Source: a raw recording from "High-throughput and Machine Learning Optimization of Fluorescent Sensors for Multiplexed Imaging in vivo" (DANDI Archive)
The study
The project optimizes genetically encoded calcium indicators and asks how well they report neuronal activity in vivo. Neurons in the primary visual cortex of living mice expressed one green (eGCaMP2+ or jGCaMP7s) or red (jRGECO1a or jRCaMP1b) sensor. Several fields and depths per mouse were filmed by two-photon microscopy, during spontaneous activity (green) or drifting gratings (red).

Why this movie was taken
It is one of many recordings made to compare sensors, not chosen for what it shows. Mouse EG010 (90 days old, sex unknown), sensor eGCaMP2+, site 2, field 1, 100 µm deep, 10X objective, zoom 4X; no visual stimulus is listed. Left: fluorescence in gray; the sensor brightens as calcium rises with firing. Right: the same field as dF/F against each pixel's 25th percentile in this clip, from -6.9% (black) to +71.0% (white), extra smoothing, dim pixels damped; fine flicker is noise. The clip is an excerpt (raw frames 4829-6628 of 9640, 30 Hz), 12 raw frames averaged per frame, so 0.4 s apart, 0 to 59.6 s; faster events are blurred. Resized from 512 to 384 px; scale not recorded; motion and bleaching not corrected; picture possibly rotated or mirrored.

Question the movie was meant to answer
Does eGCaMP2+ fluorescence change in this field during spontaneous activity, and if so where, when and by how much?

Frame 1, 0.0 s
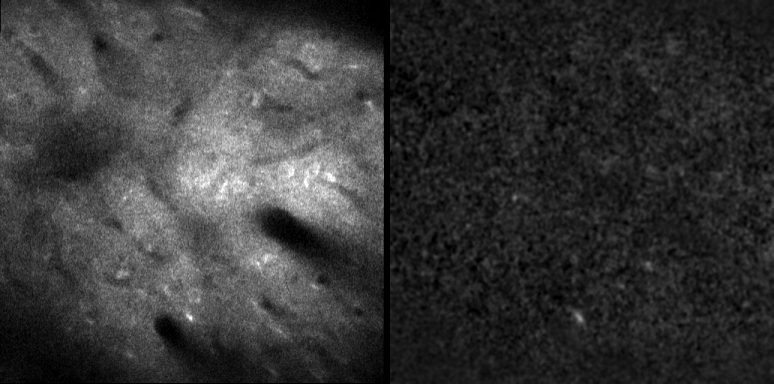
These are neurons of the superficial visual cortex in a living mouse, about 100 µm down, probably near the layer 1 to layer 2 border. At this depth a dense felt of dendrites and axons, the neuropil, surrounds scattered cell bodies, and here it supplies most of the eGCaMP2+ fluorescence. Blood vessels carry no sensor and absorb light, so they run through the tissue as dark streaks and thick shadowed trunks. When a neuron fires, voltage-gated channels admit calcium; calcium-bound calmodulin in the sensor rearranges the fluorophore and brightens it, then pumps and buffers clear the calcium over hundreds of milliseconds or longer. With no stimulus listed, any activity should come from ongoing cortical drive, and the recording asks whether the sensor reports it.

At the start the network is mostly quiet: nearly all of the tissue sits near its own baseline in dF/F, with only noise-like grain. One small, elongated structure beside the lower vessel trunk is clearly raised and also bright in raw fluorescence, so it is probably a process or small cell part with elevated calcium, although slight tissue movement of so bright an object could mimic this. Two fainter spots, one below the bright central neuropil, are only marginal candidates. No field-wide event is under way.

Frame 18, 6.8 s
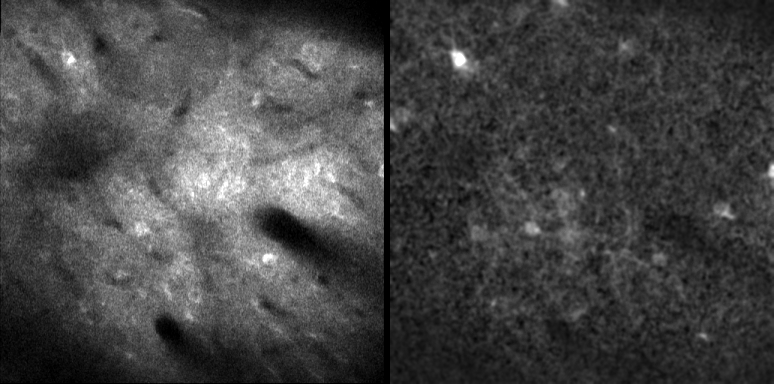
The network leaves its quiet start at once: at 0.4 s neuropil rises by about 9% dF/F across most of the field and is back near baseline by 0.8 s, probably a brief volley of shared synaptic drive to dendrites and axons. Sparse firing then follows in a changing set of neurons. A lower soma brightens at 2.0 s, fades, and fires again from 3.6 to 4.8 s, reaching the top of the scale at 4.0 s, so it probably bursts twice. A second soma near the lower vessel trunk peaks at 2.4 s as a ring, consistent with sensor kept out of the nucleus, and is back near baseline by 3.2 s. A soma in the bright neuropil is raised at 3.6 to 4.0 s, three more cells stand out at 5.6 s, and by 6.8 s those have faded while a cell in a far corner and another at the field edge are bright.

Neuropil rises again at 2.4, 3.6 and 6.8 s, by about 7 to 9%. The structure raised at 0.0 s lies where a rounder soma lights up at 5.6 s, so it may be part of that neuron. A soma below the larger vessel trunk stays bright with little dF/F, which fits high resting calcium or expression, not a new burst.

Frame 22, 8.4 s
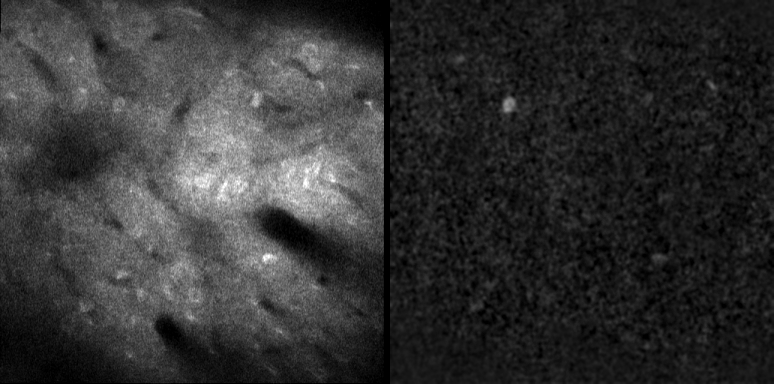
The network keeps firing sparsely and then falls nearly quiet by 8.4 s, with different cells active from one 0.4 s step to the next. At 7.2 s a ring-shaped soma at the lower edge of the bright neuropil lights up and a cell beside the larger vessel trunk remains raised; both fade by 7.6 s. The far-corner cell also fades at 7.6 s but brightens again at 8.0 s, suggesting a second burst. At 7.2 s its signal extends into an adjacent spot, perhaps a proximal dendrite or a neighbour.

The strongest new event is a round soma near the dark shadowed patch: near baseline at 7.6 s, it reaches the top of the scale at 8.0 s (at least 71% dF/F) with a faint thread beside it, possibly a dendrite. By 8.4 s it is a dim ring, so calcium unbinding and clearance dim the sensor substantially within about 0.4 s. The neuropil rise of 6.8 s halves by 7.2 s, but neuropil lifts again at 8.0 s, to about 8% in the upper tissue where these two somata fire and 5% elsewhere, and is at baseline by 8.4 s. The two cells therefore probably fired within a second, regionally weighted pulse of input.

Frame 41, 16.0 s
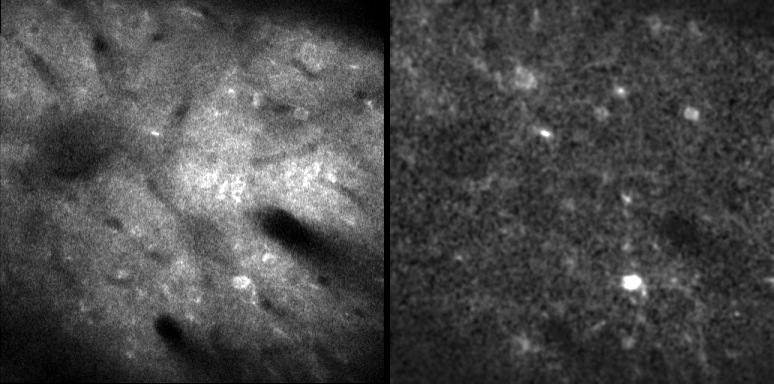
The network moves from local firing to a shared event at 16.0 s, when the neuropil brightens across most of the field, by about 11% and more strongly than at 2.4 or 6.8 s, together with several somata. Many dendrites and axons have probably received or carried a common volley of spontaneous cortical input that drove only some cells to spike. Vessels hold their position and thread-like processes brighten, favouring activity over brain movement, though a small focus shift remains possible.

The strongest responder, a soma below the larger vessel trunk beside the persistently bright cell, saturates the dF/F scale (at least 71%), with a short adjoining process that is probably a proximal dendrite.

Before this, activity stayed local: a soma and a compact bright structure at 9.6 s, near silence at 10.8 s, and a faint neuropil rise at 12.0 s. One lower soma is raised at 10.8 and 13.6 s, suggesting repeated firing. Small elongated signals at 13.6 s are probably dendritic segments crossing the focal plane. At 14.4 s at least four separate cells light together, two of them above 50%, with little neuropil change, so a small group can fire without a field-wide volley. The soma that peaked at 2.4 s is one of them and is a fading ring at 14.8 s.

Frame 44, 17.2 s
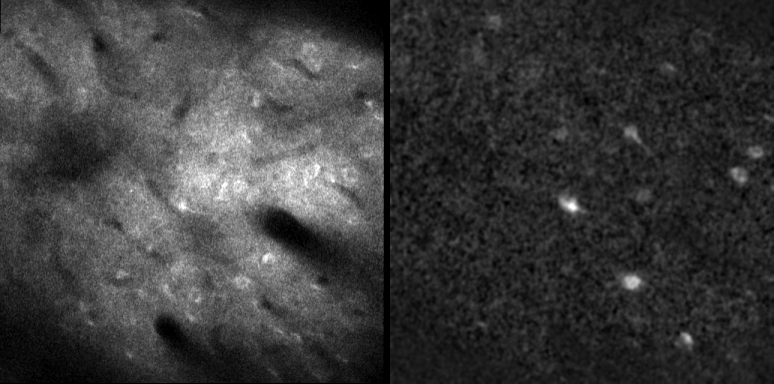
The shared volley recruits more cells at 16.4 s and then winds down gradually: neuropil is at its peak level, about 10 to 11% dF/F, at 16.0 and 16.4 s, falls to about 6% at 16.8 s and is still near 4% at 17.2 s, while individual neurons keep firing in a changing set. At 16.4 s a soma beside the larger vessel trunk goes from a marginal rise to the top of the scale, with a thread running along the vessel that is probably its calcium-filled dendrite. An upper soma already raised at 16.0 s also peaks, and two more light up within the bright neuropil.

Most of these cells dim sharply by 16.8 s, yet the soma below the trunk stays bright from 16.0 to 16.8 s and is only partly faded at 17.2 s. With the same sensor in both, this longer signal probably means continued spiking or a larger calcium load.

As the volley fades, a soma at the neuropil's lower edge fires at 16.8 s with a stubby process, and at 17.2 s another shows a tapering, dendrite-like process. This trailing activity suggests local or cell-specific drive on top of a waning common input.

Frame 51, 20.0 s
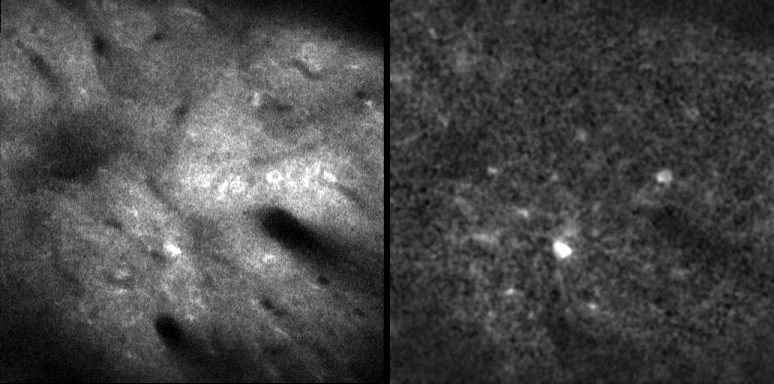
The network falls nearly silent after the volley, then begins another shared event. The long-lasting soma below the larger vessel trunk fades through 17.6 s and is barely detectable at 18.0 s, so its calcium finally clears about 2 s after it lit up; the last of the neuropil rise goes with it. One new ring-shaped soma beside the lower trunk fires at 17.6 s. By 18.4 s almost no cell is raised, which probably reflects a lull in excitatory drive.

Activity returns in steps: a faint soma and a small process at 19.2 s, a weak neuropil rise with a few cells and dendrite-like segments at 19.6 s, then a broader, patchy neuropil rise at 20.0 s, strongest around the lower cell group. There, a soma with no clear signal at 19.6 s saturates the scale (at least 71%) and stands out in raw fluorescence. The faint thread below it is probably a dendrite; the haze above could be its processes or neighbouring neuropil. A ring-shaped soma in the bright neuropil also fires. The small bright segments favour synaptic and dendritic activity, though slight tissue movement could add to the diffuse rise.

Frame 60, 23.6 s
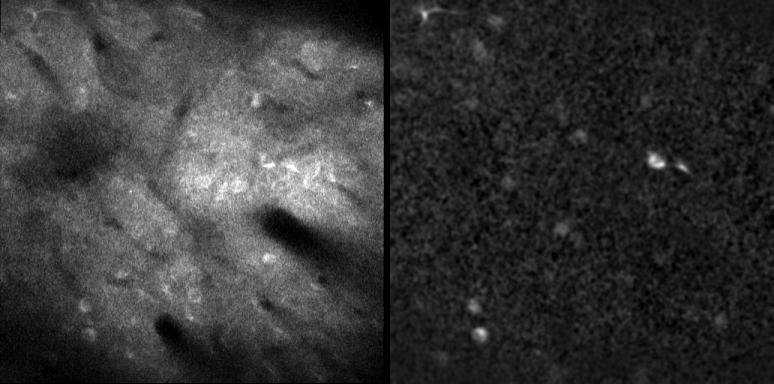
The shared event of 20.0 s only half subsides before a broader one replaces it: neuropil stays near 5% dF/F from 20.4 to 21.2 s, then rises to about 9 to 10% across the whole field at 21.6 and 22.0 s and declines to about 2% by 23.6 s. The common drive therefore probably returned within 2 s rather than giving way to purely local firing. A soma at the field edge rides this rise, climbing from 21.2 s to the top of the scale (at least 71%) at 22.0 and 22.4 s, staying raised at 23.2 s and fading by 23.6 s; the slow build-up probably reflects spikes outpacing calcium clearance. Two other somata are bright at 22.4 s, one in the lower cell group, just above the cell that saturated at 20.0 s. The haze noted there may therefore have been weak activity in this neighbour.

Compartments smaller than a cell also signal. At 21.2 s, before the broad rise, a ragged neuropil patch brightens and is weaker by 21.6 s, perhaps a dendritic tuft or local axons; an astrocyte is possible if any express the sensor. A thin branched process stands out at 23.6 s, probably a dendrite at its branch point; the same spot was already raised at 22.0 s. A compact structure with a tapering segment in the bright neuropil stays raised from 23.2 to 23.6 s, as do two neighbouring lower somata from about 22.0 s, suggesting sustained calcium entry.

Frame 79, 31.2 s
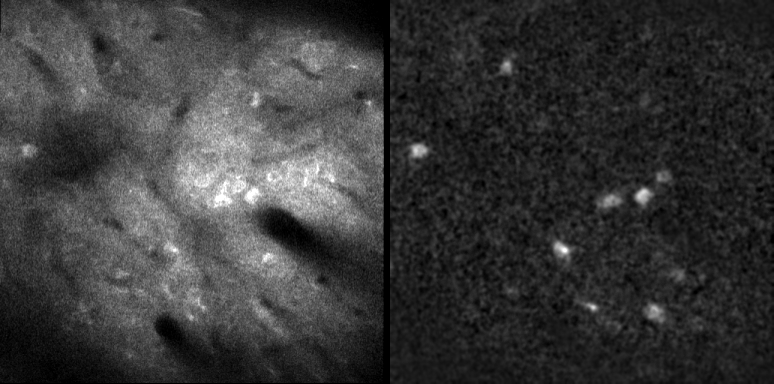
The network falls quiet at 24.8 s, fires in two local bursts between 26.4 and 28.0 s, rests for about 2 s, and then a scattered group fires together at 30.8 s. By 24.8 s the sustained structures and the branched process are at baseline, with only a trace left in one lower soma, so calcium entry has stopped and clearance caught up. At 26.4 s a soma beside the larger vessel trunk saturates the scale (at least 71% dF/F) with short threads, probably dendrites. It is still strong at 26.8 s, when a lower-group soma and a far-corner cell fire and neuropil rises by about 7%, most in the lower tissue. At 28.0 s two compact structures near the lower edge saturate while lower neuropil rises by about 10% and upper neuropil hardly changes; a slight tissue shift at this moment may add to that regional rise. From 28.8 to 30.0 s almost nothing is raised, probably because excitatory drive is low.

At 30.8 s at least six somata are active, one beside the larger trunk saturated, and neuropil rises by about 6%, so this is probably a selective subset with modest shared input. At 31.2 s most are already dimming, but a lower-group soma is still climbing to near the top of the scale, so cells peak at different steps. A tapering segment in the lower tissue is probably a dendrite.

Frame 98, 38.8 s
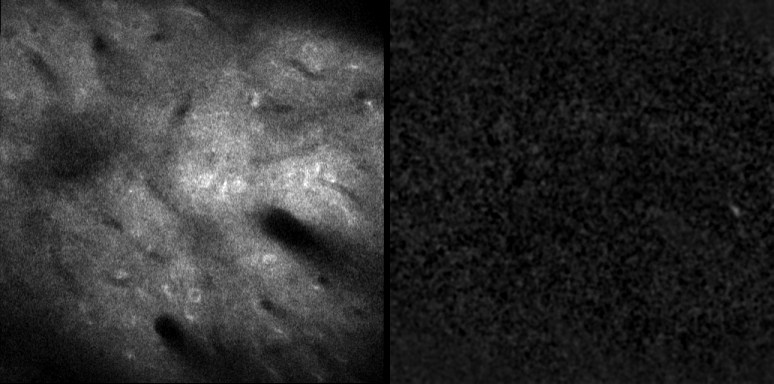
The network passes its firing from the 31.2 s group to other cells within a new shared event, then falls almost silent by 37.2 s, probably because excitatory drive drops again. By 32.0 s the group is near baseline. At 32.4 s upper neuropil lifts slightly and a soma in the bright neuropil appears as a clear ring; it saturates at 32.8 s (at least 71% dF/F), stays near that level at 33.2 s and is faint by 33.6 s. Neuropil rises with it across the field, to about 8% at 33.2 s and slightly more in the upper tissue, probably through common synaptic drive.

Two further cells join only at 33.2 s, a soma at the edge of the bright neuropil and a lower soma, both saturated. The first remains saturated at 33.6 s and both are gone by 34.4 s, so they outlast the neuropil rise, probably through continued spiking or a larger calcium load. At 35.2 s one short segment, probably dendrite or axon, is the clearest signal. At 35.6 s a soma beside a small upper vessel saturates with only weak neuropil change, an example of near-solitary strong firing; it is fading at 36.4 s beside two weakly raised neighbours.

At 38.8 s only a tiny process near the field edge signals. Ring-shaped somata remain visible in raw fluorescence without raised dF/F, showing resting cytoplasmic sensor rather than firing.

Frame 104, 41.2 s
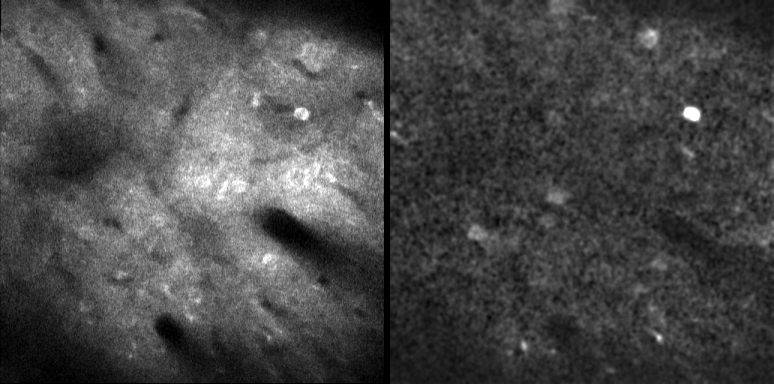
The network climbs out of its lull through single cells and then enters another shared event at 41.2 s. After near silence at 39.2 s and a few tiny process-like signals at 39.6 s, one soma in the upper bright neuropil fires at 40.0 s as a ring with a short stub, probably a proximal dendrite. It is dimmer at 40.4 s and gone by 40.8 s, when a different soma beside the dark shadowed patch is briefly active and a neuropil patch at the field edge starts to rise.

By 41.2 s neuropil is raised by about 10% dF/F across most of the field, probably from widespread synaptic drive. A soma beside a small upper vessel, only marginal at 40.8 s, saturates the scale (at least 71%) and stands out in raw fluorescence, so it probably fired a strong burst; it is the same cell that saturated at 35.6 s. A few other somata rise modestly. Ring-shaped cells in the lower group keep their outlines and the vessels hold their position, so a focus shift is unlikely to explain the diffuse rise.

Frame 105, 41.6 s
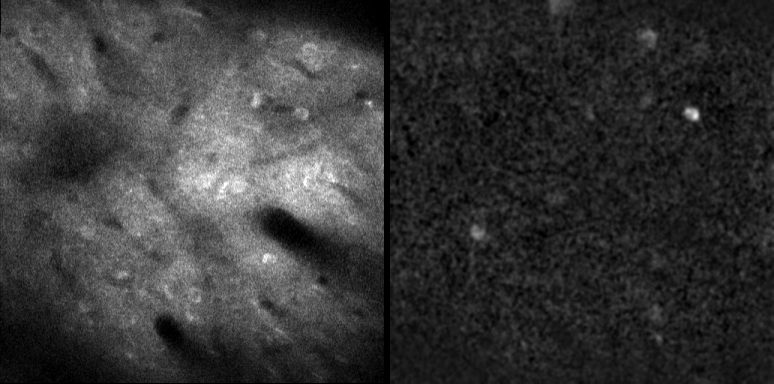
The shared event ends within one 0.4 s step: neuropil falls from about 10% to about 3% dF/F across the field, probably because the common synaptic drive stops and calcium clears from the fine dendrites and axons. Ring-shaped cells in the lower group look much the same during and after the rise, so the fall reflects calcium leaving the neuropil more than tissue returning to focus.

A few neurons outlast the event. The soma beside the small upper vessel drops out of saturation but is still the strongest signal, brighter on one side, as expected if cytoplasmic sensor surrounds a darker nucleus. Its larger calcium load is probably still clearing. The short segment below it, perhaps a dendrite, has already faded. A soma near the dark shadowed patch and another near the upper field edge remain modestly raised, so their signals are not just part of the brief diffuse rise. No new strong firing appears.

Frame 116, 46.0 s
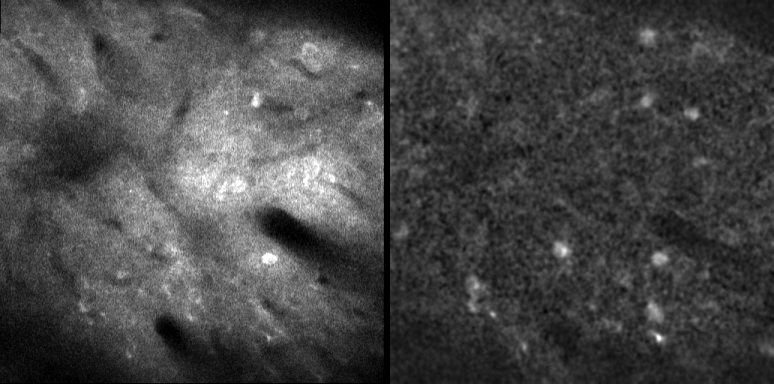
The network goes almost silent by 42.4 s, then rebuilds through single cells and two broad rises. At 42.8 s a soma beyond the larger vessel trunk fires alone, to about 55% dF/F, while neuropil stays at baseline. Neuropil lifts weakly at 44.0 s and to about 7% at 44.4 s, when an upper soma beside a small vessel, with no clear signal before, saturates the scale (at least 71%) with threads extending from it, probably dendrites filled with calcium by a strong spike burst. Neuropil is down again at 44.8 s but this soma stays near the top of the scale, and it is only faint by 45.2 s. The soma that fired at 41.2 s returned to baseline by 42.4 s and brightens from 44.0 s to a new peak at 45.6 s, so this is new firing rather than slow clearance.

At 45.6 and 46.0 s neuropil rises across the field, reaching nearly 10%, probably from shared synaptic drive. Several somata rise with it, including the persistently bright cell below the larger trunk, which gains about 45% and may be spiking on top of its high resting signal. Lower ring-shaped cells remain visible and the tissue barely shifts, so movement is not needed to explain this rise.

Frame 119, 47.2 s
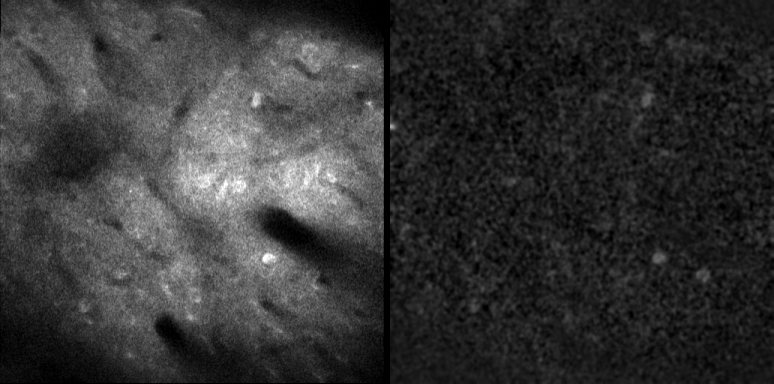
The broad rise winds down over about 1.2 s, leaving a few neurons active. The neuropil is still lifted at 46.4 s, weaker at 46.8 s and near baseline at 47.2 s, as expected if common synaptic drive tapers off and calcium clears from the fine processes. The small bright processes in the lower tissue fade over the same period. Lower ring-shaped cells stay recognisable throughout, so this decline does not need tissue returning to its focal plane.

Some cells follow their own course. The upper soma that saturated at 44.4 s, not raised at 46.0 s, nears the top of the scale at 46.4 s and stands out in raw fluorescence; it is weaker at 46.8 s and gone by 47.2 s, as expected for a second short burst. The persistently bright cell below the larger trunk declines more slowly, from about 45% dF/F at 46.0 s to about 20% at 47.2 s, which probably means continued spiking or a larger calcium load. Farther toward the field edge, one soma is raised at 46.4 and 46.8 s, then a different neighbour brightens at 47.2 s, so sparse firing continues.

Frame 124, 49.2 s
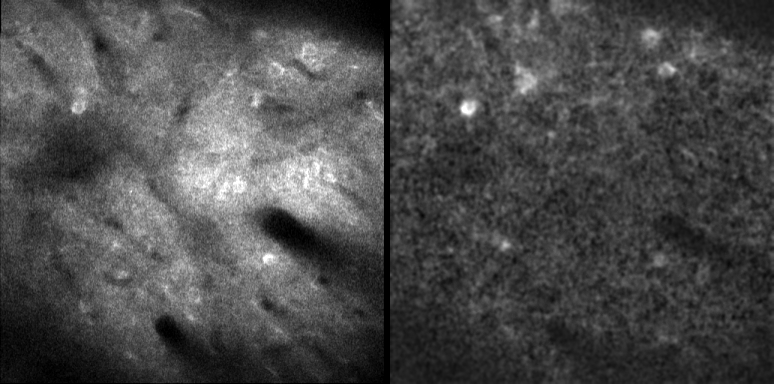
The network drops almost silent, then recruits scattered cells into another shared event by 49.2 s. The neighbour of the persistently bright cell that lit up at 47.2 s returns to near baseline at 47.6 s and brightens again at 48.0 s, so it probably fired a second burst. At 48.4 s almost nothing is raised.

Recruitment begins at 48.8 s with a few weak somata and an early lift of the neuropil, greatest in the upper tissue. A ring-shaped soma in the upper bright neuropil fades by 49.2 s, while the soma beside the dark shadowed patch climbs from faint to the top of the scale (at least 71%) and stands out in raw fluorescence. Neuropil is then raised across the field, by about 16% in the upper tissue and 9% in the lower, while the vessel trunks stay dark; this is the strongest regional neuropil rise so far. A roughly triangular patch in the upper tissue has no clear soma outline, so it may be a dendritic tuft or an out-of-focus cell. Several lower ring-shaped cells remain recognisable, as at 46.0 s, favouring shared synaptic drive, though a slight tissue shift could add to the upper weighting.

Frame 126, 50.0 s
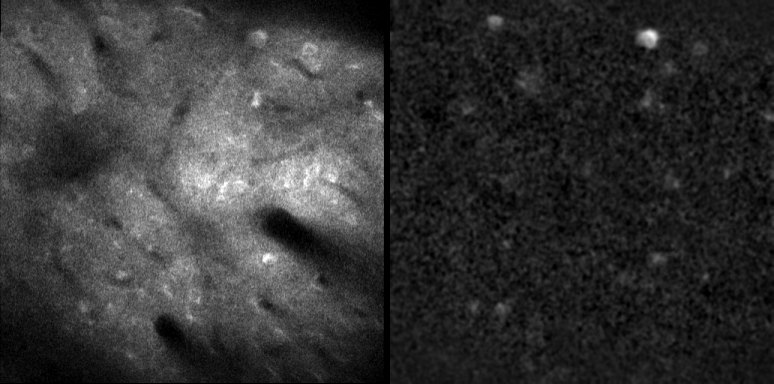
The shared event shifts from broad neuropil activity to strong firing in a few upper neurons, then collapses by 50.0 s. At 49.6 s the neuropil is still raised, and a soma near the upper field edge goes from modest to saturated (at least 71%) with thin threads extending from it, probably calcium-filled dendrites. A second upper soma, the one that fired at 44.4 and 46.4 s and already modestly raised at 49.2 s, also saturates. Meanwhile the soma beside the dark shadowed patch has already dimmed, so cells peak at different times within one volley, perhaps because each reaches spike threshold at a different moment.

By 50.0 s neuropil is near baseline, as expected if the common drive has stopped. The upper-edge soma remains brightest, its larger calcium load probably still clearing, while the second is faint. A small signal beside the larger trunk and process-like segments lasted only for the 49.6 s step. The triangular patch fades more gradually into a soft, rounded glow, making an out-of-focus soma somewhat more likely than a tuft.

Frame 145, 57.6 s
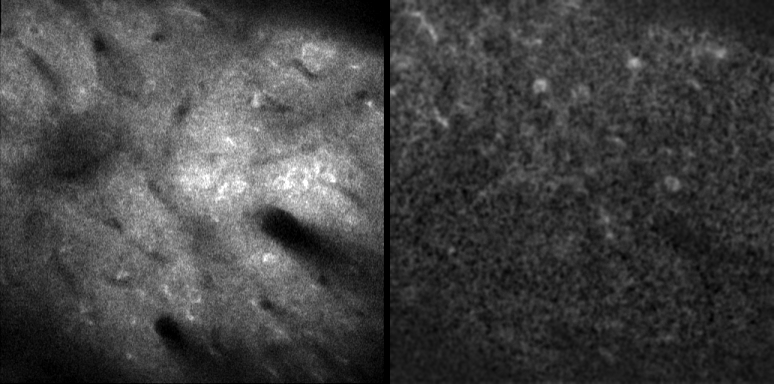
The network settles only gradually after the volley, is quietest near 53 s, and enters another shared event at 57.6 s. Neuropil lifts again by about 5% at 51.2 and 51.6 s, when an upper soma and a lower soma fire to about 60% dF/F and a compact structure with a short tail near the lower edge brightens sharply, perhaps a dendritic segment. All are faint or gone by 52.4 s, and from 52.8 to 53.6 s neuropil is at its lowest, probably because excitatory drive is low. A weak neuropil lift follows at 54.4 s without strong somatic firing. A soma beyond the larger trunk is raised at 52.4 s, silent at 53.6 s and faintly raised at 54.8 and 55.2 s, suggesting two separate bursts. Another, beside the trunk, is faint at 54.8 and 55.2 s, peaks above 60% at 55.6 s and is gone by 56.4 s.

At 57.6 s neuropil rises by about 12% in the upper tissue but only 4% in the lower, probably from shared synaptic drive that favours the upper region. Thin processes stand out, probably dendrites or axons, and a ring-shaped soma and two upper somata are moderately raised. One upper soma overlaps the edge of the earlier triangular patch, so that glow may have been this cell out of focus. The tissue also shifts slightly at this step, so movement could add to the upper weighting.

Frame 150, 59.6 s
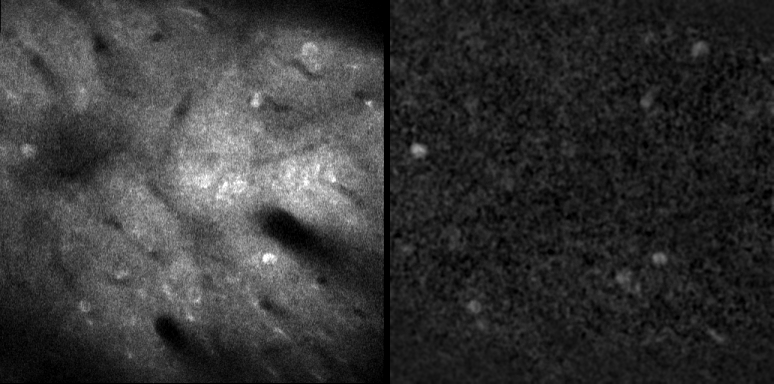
The shared event spreads from the upper tissue into the rest of the field and then fades, with different neurons peaking at different steps. At 58.0 s an upper soma that also fired at 44.4, 46.4 and 49.6 s saturates the scale (at least 71%) and a ring-shaped one in the upper neuropil fires. By 58.4 s the first is much dimmer, while a field-edge soma and a thin process, probably a dendrite or axon, light up.

Neuropil stays near 10% dF/F in the upper tissue through 58.8 s while the lower tissue catches up, from 4% at 57.6 s to 12% at 58.8 s. Synaptic drive may have spread, or a second volley may have overlapped the first; the tissue drifts slightly over the same steps, so part of the regional change could be movement. At 58.8 s the soma beside the dark shadowed patch saturates as a ring, stays strong at 59.2 s and is still raised at 59.6 s, probably because it kept spiking or took up a larger calcium load. The persistently bright cell gains about 45% at 58.8 s.

Neuropil falls to about 4% at 59.2 s and 2% at 59.6 s, with the persistently bright cell and a few others still modestly raised. Overall, eGCaMP2+ reports brief, sparse somatic firing and recurrent, weaker neuropil rises.

